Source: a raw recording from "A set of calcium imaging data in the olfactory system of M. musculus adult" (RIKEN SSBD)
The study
The authors use two-photon GCaMP imaging in living adult mice to compare activity during nasal airflow (natural breathing, artificial sniffing or continuous flow) and during odors at several dilutions, in sensory neurons, their glomerular axon terminals and mitral/tufted cells.

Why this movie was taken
It is one trial of a concentration series with acetophenone, guaiacol and blank trials. The mouse is tracheotomized; artificial sniffing runs at one cycle per 0.6 s (inferred). The odor is guaiacol 1:2700 (inferred from the file label). Mitral/tufted cells carry GCaMP3, brighter when calcium rises; the structures are inferred to be their dendrites in glomeruli. Both panels show the same 453 x 24 µm strip, 0.66 µm per pixel, enlarged 3x. Top: fluorescence in gray, lightly smoothed. Bottom: dF/F against the mean of 48-53 s, 4 µm blur: black no change, red +30%, yellow +80%, white +150% or more, blue -25%, cyan -50%. 214 frames, 0.103 s apart, each the mean of 3 scans, cover 48.0 to 69.9 s of a 73 s recording. Stimulus times are not recorded; onset near 55 s is inferred from other sampled trials. No motion or bleaching correction; detector offset not subtracted.

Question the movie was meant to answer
Does fluorescence along this strip change during the guaiacol trial or with the sniff cycle, and if so where, when and in which direction?

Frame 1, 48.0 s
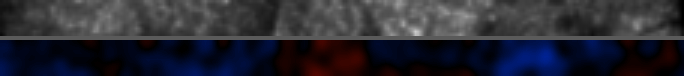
The strip crosses the input layer of the olfactory bulb, where mitral and tufted cells spread their apical dendrites into glomeruli. Each glomerulus collects axons from sensory neurons that share one odorant receptor. Those axons release glutamate onto the tufts, and calcium enters through receptors and voltage-gated channels, so GCaMP3 brightens with dendritic excitation. Periglomerular and granule cells inhibit the same neurons, so a tuft can also fall below its resting level. In other work, many sensory neurons respond to airflow pressure as well as odor, which lets sniffing alone drive the bulb rhythmically. Here the tracheotomy separates nasal flow from breathing, and the trial asks what dilute guaiacol adds to, or takes from, that airflow-driven activity.

The mitral/tufted dendrites are now probably in their pre-odor state. Mottled neuropil fills most of the strip, with darker gaps that probably mark borders between glomeruli. Activity is uneven: a patch beside the sharpest dark border sits modestly above its own 48–53 s mean, while another, beyond the brightest neuropil, sits modestly below it. Separate glomeruli may be at different points of a sniff-driven or spontaneous cycle, but one frame cannot distinguish this from noise or slight tissue movement.

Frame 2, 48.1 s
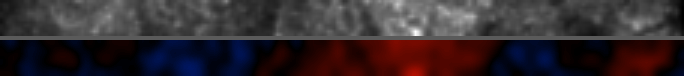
The mitral/tufted dendrites in the brightest neuropil have probably just received a burst of excitation. Within about 0.1 s their GCaMP3 signal goes from about the local mean to roughly 11% above it, 15% in the brightest parts, across some 80 µm, about the width of one glomerulus (median about 78 µm in mice, PMC12686850). Tufts there share sensory input and are coupled to one another, so calcium would tend to rise across the whole glomerulus together. The brightest spot brightens without shifting sideways, which argues against lateral tissue movement, though not against a small focus change.

A second patch near the far end, past the dim neuropil, also rises modestly. The patch beside the sharp dark border stays mildly raised, while the dim neuropil between the two rising patches remains below its mean. Odor is not expected yet, so airflow or spontaneous firing is the likelier drive; a sniff-locked cause would require recurrence about every 0.6 s, or six frames.

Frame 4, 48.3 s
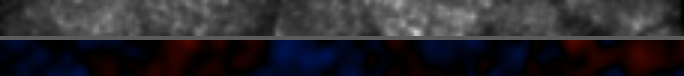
The burst in the brightest glomerulus is brief: within about 0.2 s, its mitral/tufted tufts fall back to about their 48–53 s mean, with parts slightly below. When glutamate release pauses, calcium is pumped out and local inhibition can shorten the response. GCaMP3 typically decays over several tenths of a second, so such a quick fall is plausible only because the mean itself probably includes activity; a brief focus change remains possible.

Other tufts behave differently. Those at the far end stay raised throughout and reach their highest, about 7%, one frame after the brightest glomerulus. Those beside the sharp dark border, on the same side as the brightest glomerulus, fall from about 5% above the mean to 4% below it, while those across the border rise from about 5% below to 3% above. These opposite changes argue against a uniform brightness change and would fit glomeruli following airflow at different phases. They exceed the random flicker of small patches, about 2%, but no cycle has repeated yet.

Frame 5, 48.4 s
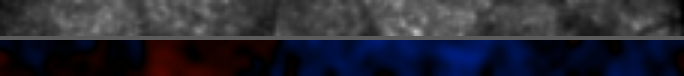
The mitral/tufted dendrites beyond the sharp dark border are now mostly in a low phase, with calcium draining faster than new input replaces it. The brightest glomerulus continues down, to roughly 7% below its 48–53 s mean, and the dip spans some 150 µm, including neuropil on either side of it, so it probably covers more than one glomerulus. The far-end tufts, still raised a frame ago, drop to or slightly below their mean, ending their rise later than the brightest glomerulus did.

On the near side of the border, a patch about 60 µm wide instead stays raised, around 4% above its mean. These opposite signs suit glomeruli driven at different phases, perhaps sharpened by inhibition between them, although a slight tissue tilt could also raise one side and lower the other. The brightest glomerulus has gone from its peak to a low phase in about 0.3 s, half the inferred sniff cycle; sniff locking predicts its next peak near 48.7 s.

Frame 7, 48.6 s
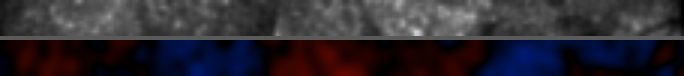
Mitral/tufted dendrites in the brightest glomerulus are probably being excited again. Their calcium signal bottomed at 48.5 s, roughly 11% below the 48–53 s mean, then returned to slightly above it within one frame. The trough came about 0.4 s after the 48.1 s peak. This upturn fits the predicted peak near 48.7 s, but one rebound does not establish sniff locking.

The neuropil between the sharp dark border and the brightest glomerulus, about 5% below its mean at 48.4 s, has risen to about 7% above it and so leads the brightest glomerulus. Just across that border, the tufts that were raised at 48.4 s have fallen to about 5% below theirs. The change of sign follows the anatomical border, as expected if separate glomeruli receive separate input. Dim neuropil past the brightest glomerulus and most far-end tufts stay low. Because nearly the whole strip dipped at 48.5 s, a brief focus change may contribute to the fast rebound.

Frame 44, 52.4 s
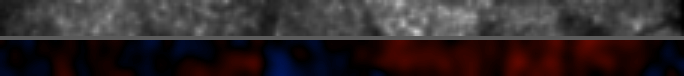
The mitral/tufted dendrites are still cycling around the same pre-odor level, with no sustained shift since 48.6 s, and sniff-locked drive is now better supported: every active glomerulus repeats with a period of about 0.60 s. The brightest glomerulus is above its mean at 51.8 s, falls to roughly 13% below by 52.1 s, and is about 9% above again at 52.3 s.

Separate glomeruli keep different phases. Tufts between the sharp border and the brightest glomerulus peak first, at 52.2 s, and are already dipping now, while the brightest glomerulus and far-end tufts remain raised. Tufts across the border follow the brightest glomerulus by about 0.2 s, high at 51.9–52.0 s and low at 52.2–52.3 s. The 52.2 s pattern resembles 48.6 s, 3.6 s or six sniffs earlier. Airflow-sensitive input arriving at different latencies, shaped by local inhibition, probably produces this order; in other work, sniff-driven mechanosensation makes bulb output oscillate in a glomerulus-specific manner (cited in PMC12506969). The stable phases weaken the idea of a one-off focus change, though rhythmic tissue movement could still contribute.

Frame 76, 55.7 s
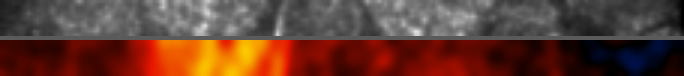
Guaiacol has probably reached the sensory neurons, and two separate sets of mitral/tufted tufts are excited. At 55.1 s the strip is still within its pre-odor range. By 55.2 s two patches, each about 85–90 µm wide, rise together: the brightest glomerulus and the tufts across the sharp border from it. Both reach about 40% by 55.3 s, well beyond the airflow-driven swings. The neuropil between them stays near 10%, so a focus change or general arousal is unlikely.

The two responses probably differ in cause. In a blank trial of the same field, the brightest glomerulus alone rises to about 45% at nearly the same moment, so its onset could come from a valve-related flow change or residual odor. The tufts across the border do not rise in that trial, so their response is the better sign of guaiacol.

The responses also diverge in time. The brightest glomerulus falls to about 15% by 55.6 s. The tufts across the border hold their calcium, then step up to about 50–60% now. That second rise, roughly one sniff after the first, probably adds a new odor pulse to calcium not yet cleared. The far-end tufts briefly rise, then dip slightly, little different from before.

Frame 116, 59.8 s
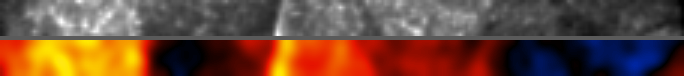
The guaiacol response has spread to two more sets of mitral/tufted tufts while the first responders fall quiet. From 55.8–55.9 s, about one sniff after the first rise, calcium climbs in the tufts between the border and the brightest glomerulus and in the roughly 95 µm near-end glomerulus. The near-end tufts reach about 75% by 56.6 s and now pulse between 45 and 75%. Their processes brighten in place and stop abruptly at the quiet neighbour, arguing against tissue movement. The intermediate tufts peaked near 65% at 57.3 s and now pulse between about 30 and 50%. Odor building up in the nose, weaker receptor affinity or slow release from inhibition could explain the delay. An odor-off effect is unlikely so soon after onset.

The tufts across the border sink to their pre-odor mean by about 58.5–59 s, except a rim by the border still 10–15% up, and their sniff swing nearly vanishes. Receptor adaptation or lateral inhibition probably holds them at a steady level.

The brightest glomerulus still pulses between about 15 and 45% each sniff. In the blank trial its rise has mostly faded by this time, so guaiacol probably sustains it here. Far-end tufts keep their rhythm around a mean about 4% lower, much as in the blank, so inhibition there is not shown.

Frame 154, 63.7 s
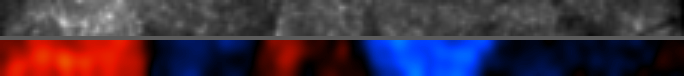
The guaiacol response ends in an abrupt change at about 61.3 s that reaches several glomeruli at once. The brightest glomerulus jumps to about 60%, the intermediate tufts to nearly 60%, and the near-end tufts climb from 60% to about 100%, staying above 90% until 62.1 s with shallower pulses. In acetophenone trials of the same field, the intermediate tufts and the near-end glomerulus also rise at this time. A stimulus switch is therefore likely, probably odor offset about six seconds after onset.

The brightest glomerulus then goes from excited to strongly suppressed, below its mean by 62.0 s and about 26% below by 63 s, deeper than its pre-odor troughs of 10–13%. The drop stops at the glomerular edges, so bleaching or general dimming is unlikely. Its tufts have almost no sniff swing, while the first responders regain theirs from about 62.4 s, so airflow continues. Adapted sensory neurons, presynaptic inhibition or inhibition of the tufts could do this. In both acetophenone trials this glomerulus falls as far within about two seconds of onset, after only a small pulse, so strong prior excitation is not required.

The near-end glomerulus falls to 30–36%, and the intermediate tufts to about 6–10%. Far-end tufts dipped to about 11% below around 62 s and are recovering. Calcium clearing after odor offset would fit.

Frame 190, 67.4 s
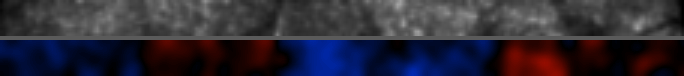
The mitral/tufted tufts are returning to airflow-driven activity as the guaiacol response ends. The formerly brightest glomerulus has regained its sniff rhythm, first faintly from about 64.9 s and then more strongly: calcium falls to about 20% below its mean at 67.1 s, then returns almost to the mean by 67.3 s. First responders are highest at 66.9–67.0 s and lowest at 67.2–67.3 s, trailing this glomerulus by about 0.2 s, as at 52 s. Its loss of rhythm at 63.7 s was therefore reversible, which fits adaptation or inhibition wearing off and argues against damage or bleaching.

Recovery is uneven. The near-end glomerulus cleared its raised calcium by about 65.5 s and sits slightly below its mean. Tufts between the border and the brightest glomerulus have gone from mildly raised to about 10–14% below, and stay low throughout the cycle with about a third of their former swing. In the blank trial these tufts keep their full rhythm near their mean at this time, so bleaching is an unlikely cause. This resembles a later, shallower version of the suppression at 63.7 s, so late-excited glomeruli may also recover late, probably through adapted receptor input or lingering inhibition. Odor offset earlier in the trial seems likely, but remains unrecorded.

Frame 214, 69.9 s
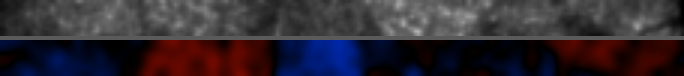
The formerly brightest glomerulus has regained its full airflow rhythm, so its mitral/tufted tufts have largely recovered from guaiacol. Their calcium falls to about 14% below the mean at 69.5 s, rises to about 7% above it at 69.7–69.8 s, then returns near the mean now. That is close to the pre-odor swing, around a slightly lower level. The tufts across the border dip at 69.6 s and reach about 11% above their mean now, trailing this glomerulus as they did before odor. The dim neuropil beyond it, raised at 67.4 s, instead dips at 69.7 s, which argues against a shared focus change.

The tufts between the border and this glomerulus have not recovered: they remain about 7–14% below their mean all cycle, with less than half of their pre-odor rhythm. Suppression lasting more than four seconds while neighbours cycle suggests that receptor input to this glomerulus is still adapted, or that local inhibition still holds it down. Bleaching is unlikely, because the same tufts stay within about 2% of their mean, with full rhythm, in the blank trial. The odor's effect thus outlasts its excitation, glomerulus by glomerulus.

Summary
Mitral/tufted dendrites collect sensory input glomerulus by glomerulus, while local interneurons restrain them. Before odor, their calcium swings every 0.60 s by about 5–12% either side of the mean, probably following airflow, and neighbouring glomeruli keep fixed, different phases. At 55.2 s the brightest glomerulus and the tufts across the sharp border rise first, to about 40% by 55.3 s; the tufts across the border reach 50–60% at 55.7–55.8 s. About one sniff later the near-end and intermediate glomeruli join, pulsing with each sniff up to about 80% and 65%.

The first responders return to their mean by about 59 s and lose their sniff swing. At about 61.3 s several glomeruli jump, probably at odor offset: the near-end glomerulus reaches about 100% and clears by about 65.5 s. The brightest peaks at about 60%, collapses to 26% below its mean without rhythm, and recovers by 69.9 s, while the intermediate glomerulus is still suppressed.

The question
Yes: fluorescence changes during the trial, in both directions and by glomerulus. Increases run from 55.2 s to about 58.5 s across the border, to 61.8 s in the brightest glomerulus, to about 64 s in the intermediate tufts and to 65 s at the near end. Decreases follow in the brightest glomerulus from 62 s and in the intermediate one from about 65 s. Far-end tufts change little apart from a dip near 62 s. Sharp edges and opposite signs argue against movement or bleaching.

The sniff cycle also shows: the 0.60 s rhythm precedes the response, rides on the raised near-end, intermediate and brightest signals, and vanishes during suppression. Cause is only partly settled. In one blank trial of the same field, the brightest glomerulus alone rises to about 45% near 55.5 s and fades over about four seconds, so its onset here cannot be credited to guaiacol. Responses across the border, at the near end and in the intermediate tufts are absent from that blank. Stimulus and sniff times remain unrecorded.

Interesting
First, the abrupt rise at 61.3 s is not unique to guaiacol: acetophenone trials at two dilutions also rise then in the near-end and intermediate glomeruli. Offset, a flow change at the valve or release from inhibition could produce it. I am confident of the timing but not its cause. Varying odor duration while recording valve and flow would show whether it follows offset.

Second, rhythm is lost glomerulus by glomerulus: in the first responders by about 58.5 s, in the brightest from 62 s, and mostly in the intermediate one after 65 s. In the acetophenone trials the brightest glomerulus falls about 25% below its mean within two seconds of onset, after only one small pulse, and stays silent to the end. Strong excitation is therefore not needed to suppress it, which favours inhibition or reduced receptor input over adaptation alone; the guaiacol case may differ. Imaging sensory axon terminals in the same glomeruli, then blocking GABA receptors locally, would separate these.

Third, the near-end glomerulus has only a weak rhythm before odor, about 2% either side of its mean, but strong pulses during it, so odor may lift weak airflow input above threshold. Alternatively, each sniff simply delivers a pulse of odor. In the blank trial its airflow rhythm is about three times larger, so the weak baseline may belong to this trial. Comparing continuous flow with sniffing, across dilutions, would test it.

